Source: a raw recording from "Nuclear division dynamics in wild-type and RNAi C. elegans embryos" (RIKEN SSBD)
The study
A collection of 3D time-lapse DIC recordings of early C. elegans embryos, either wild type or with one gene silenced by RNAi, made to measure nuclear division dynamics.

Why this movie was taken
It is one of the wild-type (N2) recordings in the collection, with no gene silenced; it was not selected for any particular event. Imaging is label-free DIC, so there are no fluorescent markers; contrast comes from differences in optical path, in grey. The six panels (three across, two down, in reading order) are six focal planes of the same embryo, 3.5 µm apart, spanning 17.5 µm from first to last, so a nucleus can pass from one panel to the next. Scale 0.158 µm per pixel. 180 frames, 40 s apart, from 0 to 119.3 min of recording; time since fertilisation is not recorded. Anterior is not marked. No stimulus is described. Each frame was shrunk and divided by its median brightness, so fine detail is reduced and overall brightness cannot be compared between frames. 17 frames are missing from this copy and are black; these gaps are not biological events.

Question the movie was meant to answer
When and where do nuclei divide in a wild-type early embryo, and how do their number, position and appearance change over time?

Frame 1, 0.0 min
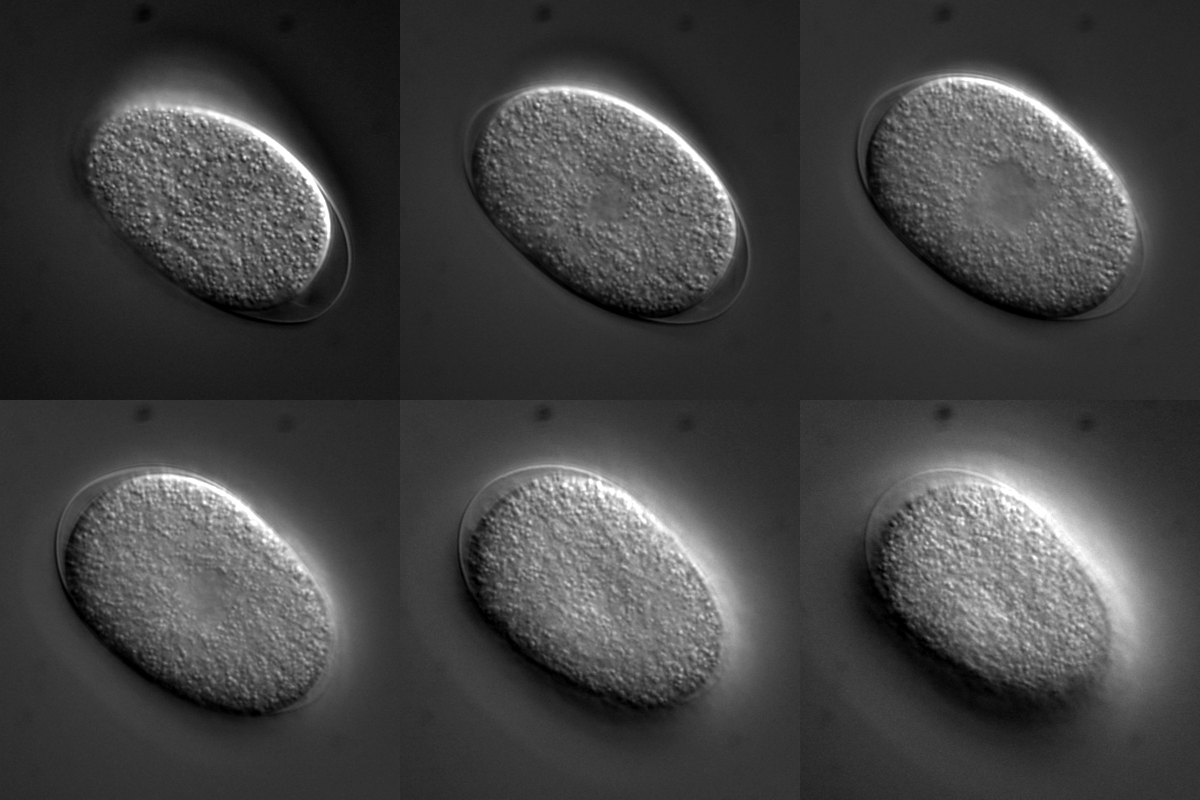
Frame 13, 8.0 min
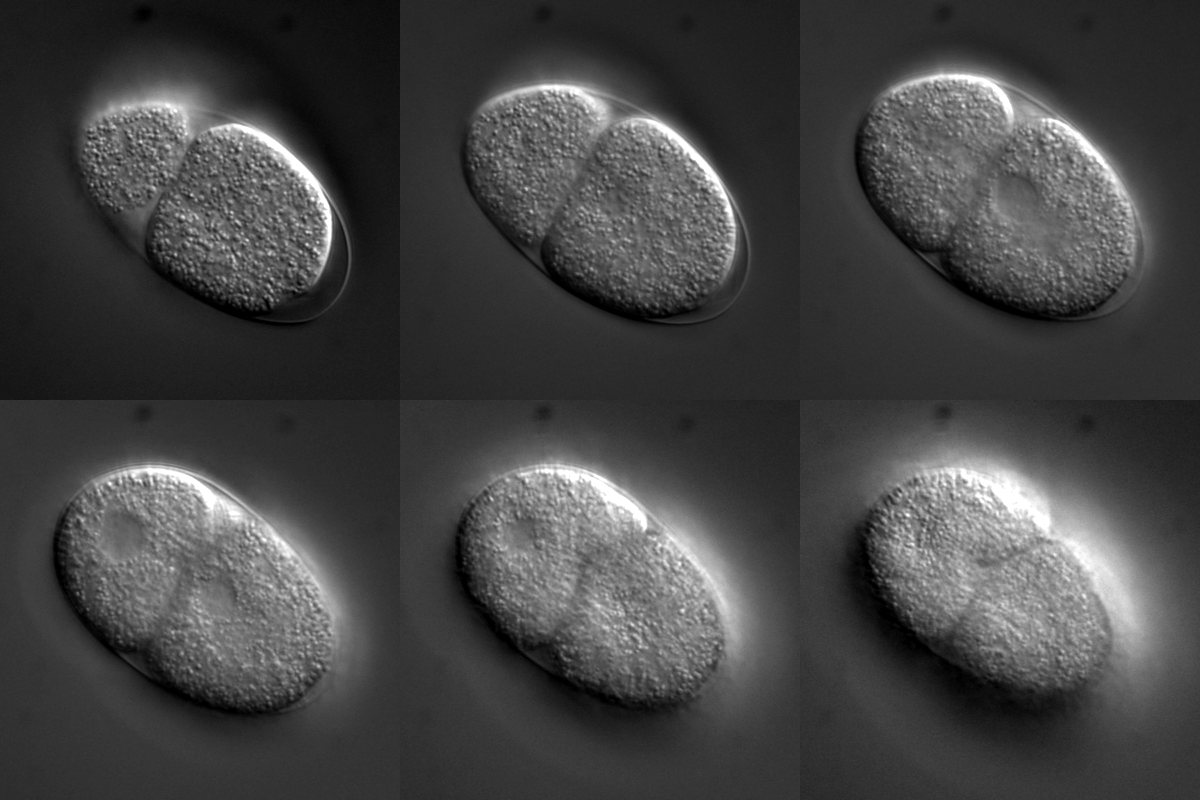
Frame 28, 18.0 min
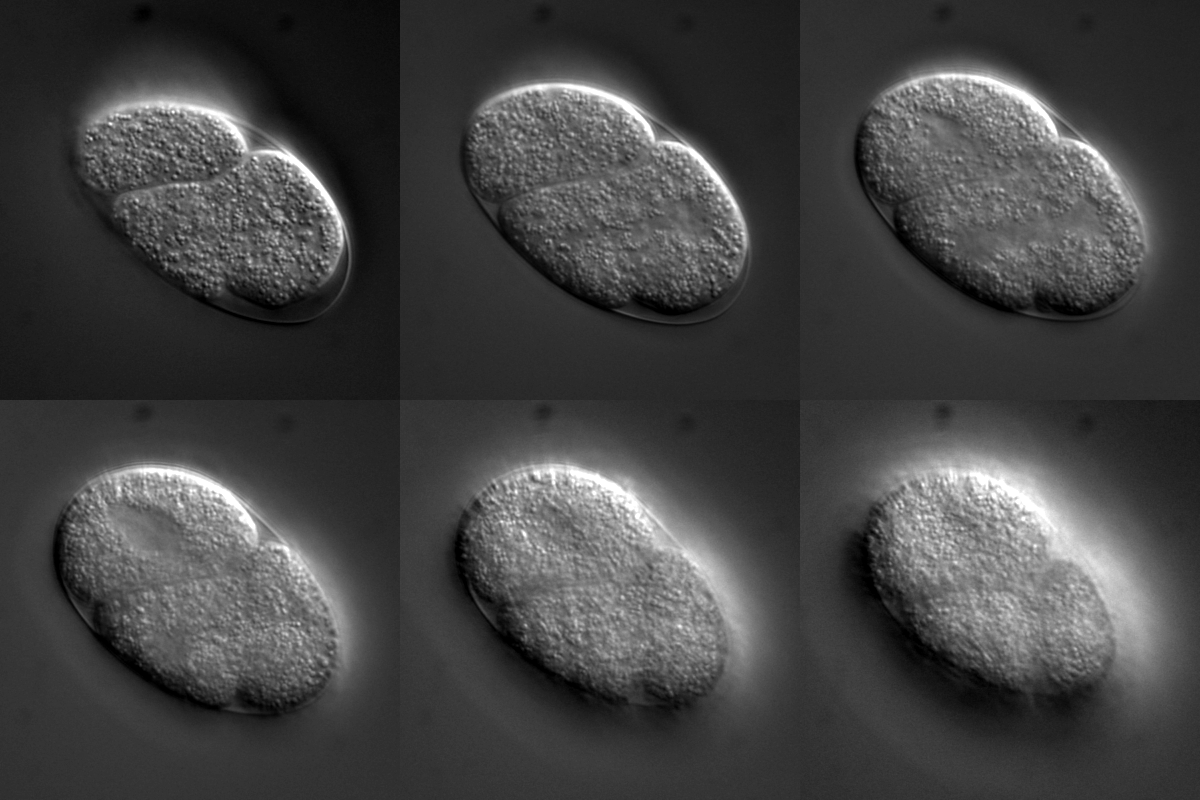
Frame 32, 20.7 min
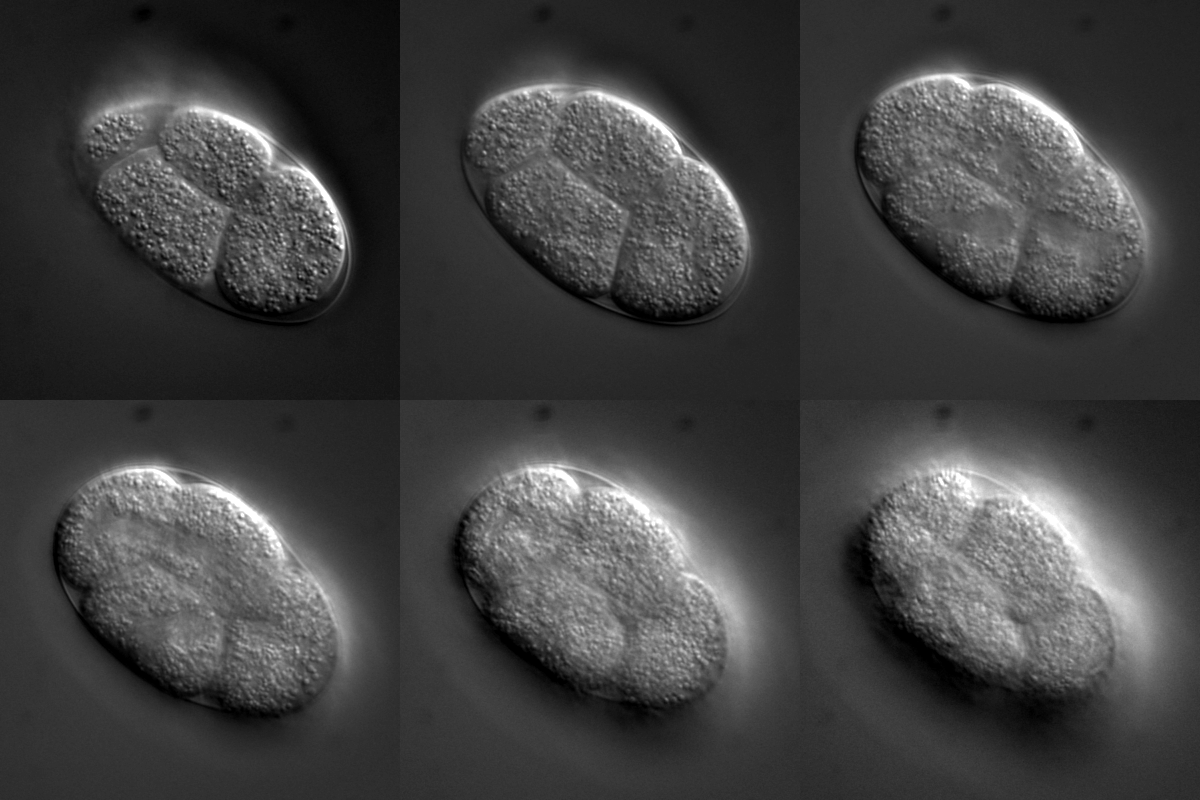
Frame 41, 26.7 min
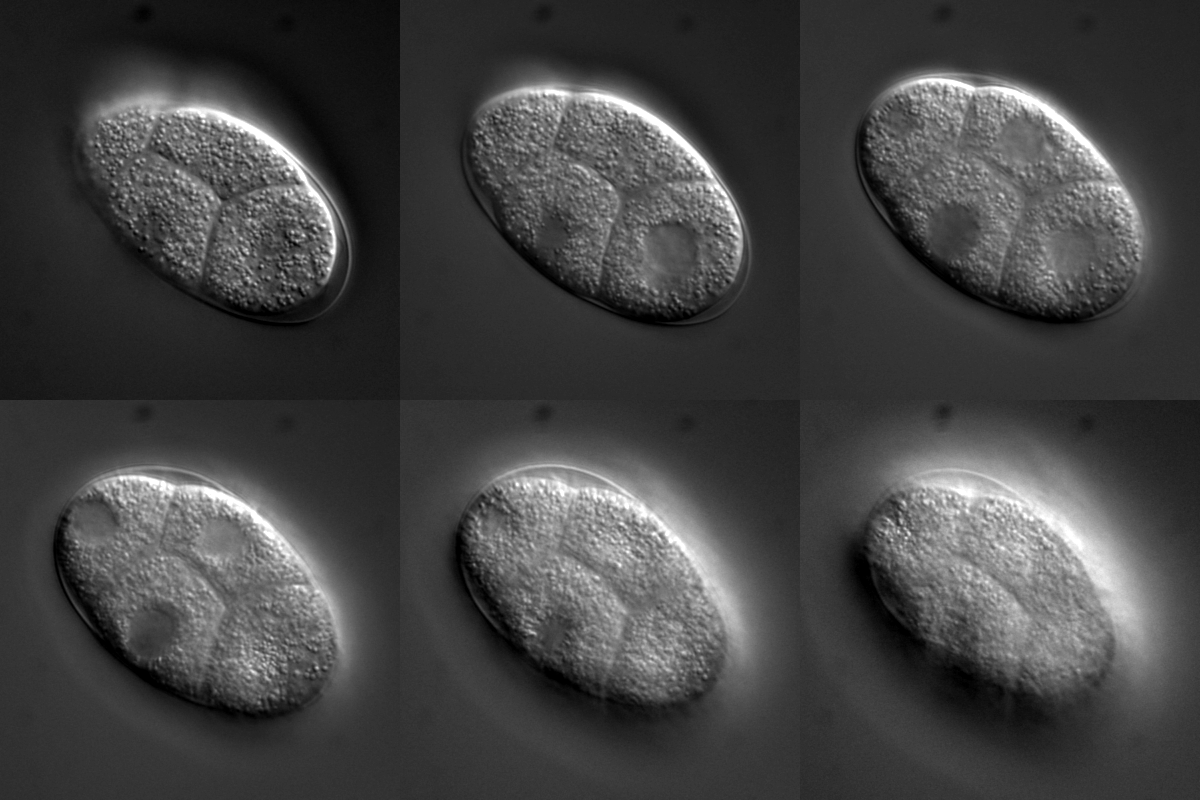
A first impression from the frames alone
AB's centrosome axis seems to start along the focal depth, then the cell divides mainly in the slide plane. Seen: at 13.3 min AB shows a star of radially aligned granules in plane 1, above a nucleus clearest in planes 2-3, and a bright central patch in the deepest plane under the same cell. By 18-20 min AB's clear zone is stretched obliquely in the slide plane and the new partition appears at a similar place in most planes. Inference: if the shallow star and deep patch are the two asters, the spindle axis turned by a large angle in about 5 min. Established: AB sets up its spindle across the embryo's long axis and then skews. A turn from depth into the slide plane would suggest that mild compression helps choose the dorsal-ventral azimuth. The notes describe the shallow aster but not this reorientation.

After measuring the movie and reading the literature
Tilted AB spindle flattens before dividing
In this worm embryo the front cell's division machinery is tilted through the depth of the embryo shortly before division and lies flat about 80 seconds later, a known behaviour of slightly squashed embryos; how steeply it began is not established, and the bright deep patch taken for one pole is mainly the out-of-focus nucleus.

The first reader proposed that the spindle of AB, the larger cell of the two-cell embryo, begins along the focal depth and turns into the slide plane, citing a star in the shallowest plane, a bright patch in the deepest, and a flat division figure later.

What fails comes first. The deep patch is as granular as, or more granular than, its surround, is half of a shading pair present before the star, disappears with the nucleus, and has a counterpart under P1's nucleus. It is out-of-focus nuclear shading, and meets one of the reader's stated refutation conditions. No lower aster was resolved. A steep starting axis is also unproven: a round nucleus sampled every 3.5 µm gives a high nominal elevation, and the P1 null gives 55-84 degrees and the same fall when P1 divides. AB before frame 25 is not more elongated than that null.

What survives is narrower. The star is real: plane 1 over the AB nucleus becomes granule-poor from frame 19, texture falling from about 1.15 to 0.5-0.7. At frames 25-26 AB's clear zone is elongated (ratio 2.53, 3.57) and oblique (49, 26 degrees), displaced 7-14 µm sideways between planes, well beyond the null at three thresholds, and still so when plane 1 is dropped. At frame 27 it is 5-12 degrees, and the furrow notch appears at frame 28. That is about 40 degrees in 80 s, rather than a turn from full depth over five minutes.

The same oblique-then-flat sequence passes the strict criterion in 4 of 6 movies including this one (3 of 4 wild type) and in the remaining two at two of three thresholds. No uncompressed embryo is available.

The record does not mention it. Middelkoop et al. 2024 (PMC11194556) show with labelled spindles that AB in compressed embryos has a randomly oriented metaphase spindle that rotates in anaphase to the long axis as the ring forms, and that uncompressed embryos show no preference. A same-group method paper used agar pads and coverslips, so flattening is plausible; neither compression nor mechanism is tested here.

Verdict: star seen, oblique-to-flat turn supported, deep aster rejected, steep start untested. The surviving part is known biology, of low interest as a discovery.

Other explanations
1) Deep patch is the second aster: about 5%. It is granule-rich, too deep, predates the star, goes with the nucleus and occurs under P1. Out-of-focus nuclear DIC shading: about 90%.
2) Depth blur of a round nucleus followed by a flat spindle, no true turn: about 20%. For: P1 null gives high elevation and the same fall. Against: frames 25-26 are elongated and displaced sideways between planes far beyond that null; round blur does not do this.
3) Whole AB cell rotates with its spindle: not excluded; this is the published mechanism.
4) Drift, focus jump, missing or spliced frames: unlikely; no black frame between 16 and 46.
5) Only the AP-DV skew: unlikely; that is the azimuth change continuing after elevation is about 12 degrees or less.
RAW-DATA HANDLING: planes are single optical sections tiled side by side, not projected or averaged. Downscaling and median division cannot create a between-plane displacement that changes with time. Coarse 3.5 µm sampling, out-of-focus light and uncorrected fixed lateral offsets between panels can create high elevation and the deep patch, and did; a fixed offset cannot explain AB shift growing from under 2 to 13.7 µm while P1 stays at 1.0 or less at threshold 0.5. The 40 s sampling blurs timing against the furrow.

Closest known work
Nearest: PMC11194556 (Middelkoop et al. 2024; opened, main text read in part). Same: AB sets up its spindle orthogonal to AP; in embryos compressed below aspect ratio about 0.95 the metaphase spindle is randomly oriented in the DV-LR plane and rotates in anaphase to the long axis (4.4 ± 20.2 degrees, n=40), concomitant with ring formation and onset of ingression, before the AP-DV tilt; no preference without compression. Controls starting at 30-90 degrees turned 47.2 ± 17 degrees. It makes and tests the reader's compression inference. Differs: labelled spindle and cortex with causal tests, against label-free coarse sections here. Left as new: nothing in biology; only that this public archive contains examples.
PMC7394549 (2020; abstract only, not opened): chiral flows and division-axis reorientation in the AB lineage; relevant to the later skew.
PMC6803361 (2019; keyword passages): compression-induced rotational cortical flow during cytokinesis, mainly one-cell in the passages seen.
PMC5769634 (2017; keyword passages): eggshell shape and AB axis tilt; no depth turn in the passages seen.
PMC1175842 (2005; keyword passages): same imaging type and mounting.

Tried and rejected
Elevation before frame 25 as a spindle angle: rejected after the P1 null. The first P1 control failed because plane 1 captured off-cell background. Radial score: maxima noisy, 0.06-0.12 background, nuclear-rim confounds. Per-plane embryo widths (short axis main frame 10: 27.7, 32.6, 34.6, 33.7, 32.2, 29.4 µm): affected by blur and shell, no usable thickness or compression ratio. Lower aster in planes 4-5: not resolved. klp-19 and tbx-33 not opened (limit of five).

